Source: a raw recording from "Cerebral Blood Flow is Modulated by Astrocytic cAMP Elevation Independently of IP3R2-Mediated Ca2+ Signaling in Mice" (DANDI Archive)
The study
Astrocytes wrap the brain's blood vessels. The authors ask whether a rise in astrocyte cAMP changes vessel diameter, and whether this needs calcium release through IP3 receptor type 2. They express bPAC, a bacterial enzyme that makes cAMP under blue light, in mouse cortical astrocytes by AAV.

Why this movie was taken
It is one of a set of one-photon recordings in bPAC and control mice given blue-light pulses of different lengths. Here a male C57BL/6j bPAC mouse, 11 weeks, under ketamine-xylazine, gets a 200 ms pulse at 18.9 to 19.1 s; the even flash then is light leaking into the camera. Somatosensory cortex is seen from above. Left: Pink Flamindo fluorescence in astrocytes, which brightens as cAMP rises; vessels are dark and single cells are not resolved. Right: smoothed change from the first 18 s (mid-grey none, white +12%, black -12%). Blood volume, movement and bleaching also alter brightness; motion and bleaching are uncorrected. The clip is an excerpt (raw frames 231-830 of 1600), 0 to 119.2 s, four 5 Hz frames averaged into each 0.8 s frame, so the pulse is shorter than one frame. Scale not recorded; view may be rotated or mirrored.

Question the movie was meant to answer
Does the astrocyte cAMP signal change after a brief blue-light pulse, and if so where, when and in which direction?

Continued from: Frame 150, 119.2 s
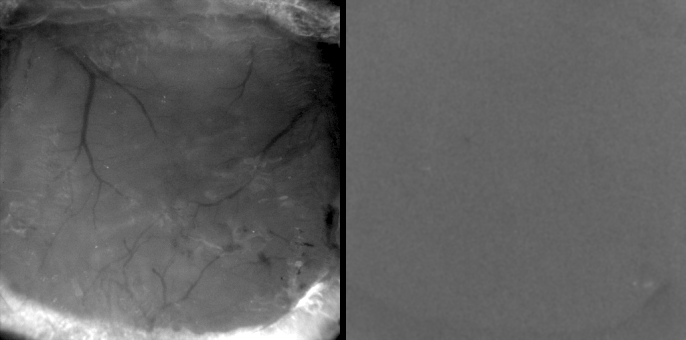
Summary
Astrocytes fill the tissue between cortical vessels and sheathe the vessel walls. Their cAMP reflects a balance between cyclases and phosphodiesterases, and bPAC adds synthesis when lit. Through 18.4 s, Pink Flamindo showed no resolved change beyond a faint drift. The 19.2 s frame jumped everywhere, from leaked light plus, around the fine branching vessels, probably an early response. From 20.0 to 21.6 s the signal rose in the dark, strongest around those vessels, where it reached about 10% above baseline by 23 s. It rose in place without a travelling front, which fits synthesis within many cells. It held near its maximum until about 30 s, then declined. Weakly responding areas lost a larger share of their gain sooner, and an oval beside the strongest zone faded ahead of the cortex around it. The opposite patch had merged with its surroundings by about 54 s, and the strongest zone by about 86-91 s. bPAC's slow return to darkness followed by phosphodiesterase clearance probably explains this course. The even map ended about 2.5% below baseline, including the rim, probably from bleaching. Pial vessels showed no clear calibre change.

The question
Yes: the cAMP signal increases after the brief pulse. It outlasts the flash at 20.0 s and still grows at 20.8 and 21.6 s, so leaked light cannot explain it. It is highest from about 23 to 30 s, at roughly 10% around the fine branching vessels and 6% in a weaker opposite patch, with little response at the rim. It is falling by 33.6 s, halves around 52 s in the strongest zone (about 42 s in the opposite patch) once drift is removed, and leaves no resolved local excess by 91.2 s.

The movie answers direction, place and timing of the sensor signal clearly. Two control mice of the same dataset, given longer pulses of 1 and 3 s, returned to baseline within about 4 s of the light, so a direct light effect on the sensor can add only to the first frames. Attribution to astrocyte cAMP is therefore well supported, but blood volume may contribute, and bleaching obscures the final level.

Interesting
1. An oval beside the strongest zone loses its signal early. A small irregular patch there responds weakly from 20.0 s. From about 38 s a larger, smooth oval emerges, and its shortfall doubles from 0.4 to 0.8% while everything fades. It halves near 46 s, against 51-52 s around it, even where the neighbouring response was smaller. The same oval appears, later, in this mouse's slower decay after a 1 s pulse, so it is a stable feature of this cortex. Weak sensor expression or a fixed veil of blood could not shorten the response; a lower bPAC dose, faster phosphodiesterases or a local rise in blood volume could. The pattern is sure, the cause unknown. A haemoglobin-reflectance recording and post-mortem bPAC, sensor and phosphodiesterase staining would separate these.

2. The strongest zone keeps its signal longest, even as a share of its own peak, and falls at a nearly steady rate. After a 1 s pulse, the same mouse reached about 15% and took until about 77 s to halve. Duration therefore grows with dose, as expected if phosphodiesterases or the sensor are partly saturated. The order is sure, the cause open. Repeat the pulse series with and without rolipram, and with a sensor of different affinity.

3. Pial vessel lines appear in the map during the rise and weaken by roughly a quarter between about 25 and 30 s, while tissue remains bright. Thereafter the largest vessel simply gains about a tenth less than its flanks. Sensor-free blood explains most of this, and movement is too small to matter. A small brief dilation is possible, but any change in that vessel's apparent width is only about 1%, within the noise. Confidence in dilation is low. Two-photon diameter scans with a plasma dye, in bPAC and control mice, would test it.

